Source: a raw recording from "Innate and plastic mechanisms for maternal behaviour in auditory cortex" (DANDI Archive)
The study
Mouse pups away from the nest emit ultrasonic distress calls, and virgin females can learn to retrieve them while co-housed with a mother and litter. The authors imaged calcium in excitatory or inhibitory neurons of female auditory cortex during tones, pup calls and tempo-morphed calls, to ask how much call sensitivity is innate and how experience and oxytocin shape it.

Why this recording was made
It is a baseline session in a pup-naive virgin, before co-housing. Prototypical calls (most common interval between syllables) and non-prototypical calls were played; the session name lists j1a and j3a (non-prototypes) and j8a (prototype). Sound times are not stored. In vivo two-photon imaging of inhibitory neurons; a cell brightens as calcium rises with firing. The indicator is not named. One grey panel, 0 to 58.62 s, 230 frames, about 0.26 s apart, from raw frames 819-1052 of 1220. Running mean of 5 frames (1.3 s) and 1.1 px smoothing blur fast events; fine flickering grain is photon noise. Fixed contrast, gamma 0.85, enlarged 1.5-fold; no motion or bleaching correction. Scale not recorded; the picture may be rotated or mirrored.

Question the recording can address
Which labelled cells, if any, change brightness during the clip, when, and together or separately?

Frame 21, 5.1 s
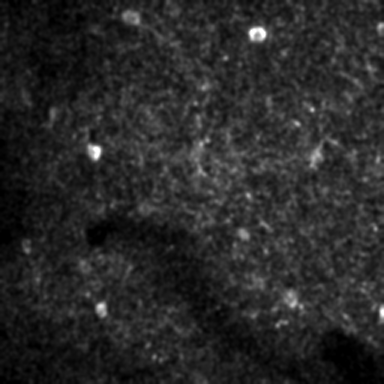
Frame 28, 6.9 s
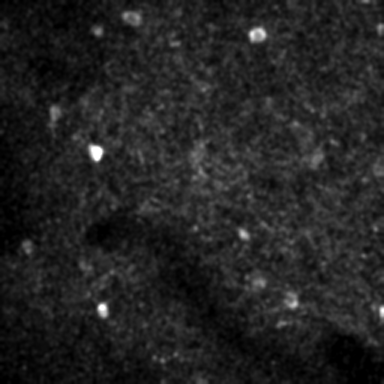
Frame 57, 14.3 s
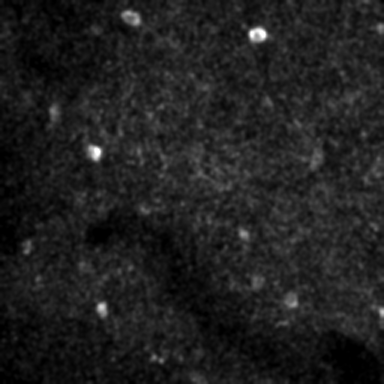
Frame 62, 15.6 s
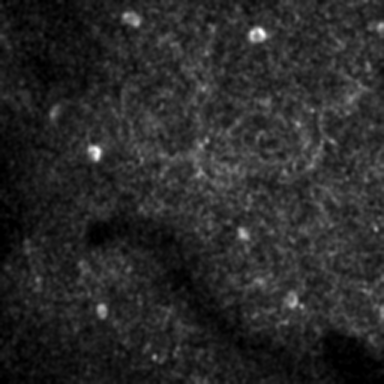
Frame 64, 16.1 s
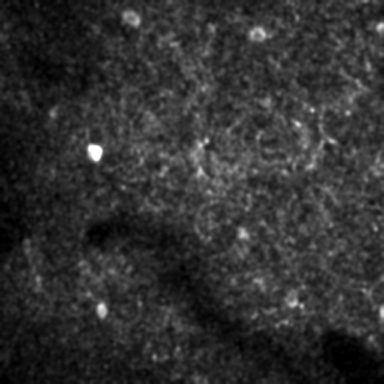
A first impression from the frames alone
Shared interneuron events recur about every 10 s, with very different sizes. Seen: the mesh peaks near 5.9, 16.4, 26.9, 36.9, 46.8 and 56.8 s, about 10.0-10.5 s apart, with rises from 15-20% (26.9 s) to three-quarters or more (46.8 s). Known: inhibitory cells in auditory cortex respond to sound, and summed calcium in neurites can report population activity. Inference: the spacing is more regular than spontaneous activity usually is, so a timed sound is a good candidate. If so, the graded sizes could reflect different calls, arousal or adaptation. It would be an innate population response in a pup-naive female, perhaps tempo-dependent. A slow internal rhythm or stimulus-locked startle is not excluded.

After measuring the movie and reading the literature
Inhibitory-neuron mesh flashes on a ten-second clock
In the auditory cortex of one female mouse that had not met pups, the fine branches of inhibitory neurons lit up together at 5 of 6 ticks of a steady 10-second cycle, and recordings from two other mice favour the same ticks, so these are probably responses to timed playback trials, although the sound times needed to prove it were not stored.

The decisive test cannot be run: no sound times or silent trials are stored, so a lock to sound itself is inference.

What is seen is firm. Fine processes of labelled inhibitory neurons brighten together across the field and fade within a few seconds. The reader's six times are accurate, from 5.9 to 56.8 s. Five of six stand above the activity between them; the 26.9 s event does not, and its spatial pattern does not match the others. It is best read as a near-failure, which leaves sizes of 0.19 to 0.63 among the five secure events.

The timing is the informative part. Peaks sit at phase 3-6 of a 40-frame cycle. Random timing of even the five secure peaks rarely does this (p = 0.0006), and shuffling the segments between troughs never did in 2000 tries. Other recordings favour the same absolute phase: 13 of 27 ticks pass threshold, concentrated in three of five movies, including two other mice. Jointly p = 0.0013, falling to 0.011 when the most helpful movie is left out. Each movie alone is weak, and two speak against: 0 of 5 ticks in one NV25 session and 1 of 5 in the same field during tempo-morphed calls. Recording lengths of 1220, 2020 and 980 frames are each 20 plus whole blocks of 40, which fits a trial schedule (lengths; arithmetic is inference).

Light leak or gain change does not fit, because the vessel core barely brightens. Image shift is small, but focus was not measured. Five-frame averaging cannot make a 40-frame cycle. The excerpt holds only six ticks, so the remaining raw frames are the obvious check.

The cell bodies follow the clock poorly: 2 of 14 reach p = 0.05. The neuron left of centre rises at 5 of 6 ticks but is also active between them. The apparent suppression of the top cell did not survive as a repeated effect once background subtraction was removed.

Hearing the calls is the most likely cause, but startle or arousal to the same trial would look alike. Graded size is real and unexplained. A three-call order found no support, and six trials cannot separate call identity, state and adaptation.

The source paper could not be opened. Its abstract says inhibitory responses to calls were measured in naive mice, so an evoked response is expected. The nearest opened paper, PMC5519560, already shows coherent, state-dependent, stimulus-driven neuropil in visual cortex. What remains is a new case of a known kind, plus a recovered clock that may help to align sessions lacking sound times.

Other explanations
Trial-locked startle, movement or arousal rather than hearing (about 20%; may coexist). For: field-wide rise. Against: no large image shift at events. Not excluded: no pupil or running data.
Slow internal rhythm (about 2%). Against: phase shared across mice (other mice alone p = 0.035).
Trigger-linked light leak or gain step (under 2%). Against: vessel core +1-8 raw versus mesh up to +163; the top cell falls by 48% at 16.4 s without background subtraction.
Focus shift (about 3%). z was not measured. The upper-left ring cell rises only 0.02-0.18 without background subtraction, while the mesh rises up to 0.63.
Size set by a repeating three-call order (about 10%). For: amplitudes three apart are loosely paired. Against: map correlation at lag 3 (0.41, 0.56, 0.07) is no higher than at other lags (up to 0.58). True call order is unknown.

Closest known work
Nearest opened: PMC5519560 (passages read). Mouse V1 neuropil is stimulus-driven, more reliable than somata, coherent over 200 um and state-dependent. Same: field-wide evoked neuropil. Left as new: only that this is auditory cortex, pup-call sessions and inhibitory-labelled processes, in few trials.
PMC7677212 (could not be opened; abstract): same data and design.
PMC12685297 (passages read): high trial-by-trial variability of sound responses in auditory cortex; mostly excitatory cells presumed, neuropil subtracted.
PMC8387235 (passages read): pup-call responses in virgin auditory cortex by photometry and single units; no interneuron imaging in the passages read.
PMC10216262, PMC6751373 (abstracts only) and PMC4641469 (abstract only): arousal, movement or adaptation and interneurons.

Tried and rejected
Rejected: light leak or gain step, gross xy motion, internal rhythm. No support: three-call cycling.
Withdrawn on checking: suppression of the top cell as a repeated clock response. Part of its fall came from subtracting a brightening surround; without subtraction it falls at 5 of 6 ticks (one of these by only 0.02), and the mean is not significant (p = 0.175).
The five-frame running mean cannot create a 40-frame cycle, though it blurs onsets by about two frames; the 58.6 s excerpt holds only six ticks of the 30 inferred, and its choice could flatter or hide regularity. The response window was chosen after seeing all traces; a window-free profile test gave a similar result.
Not testable: call identity, arousal, habituation, silent trials. Searches 12-14, 16-19 and 23 found no paper on interneuron neuropil responses to pup calls.

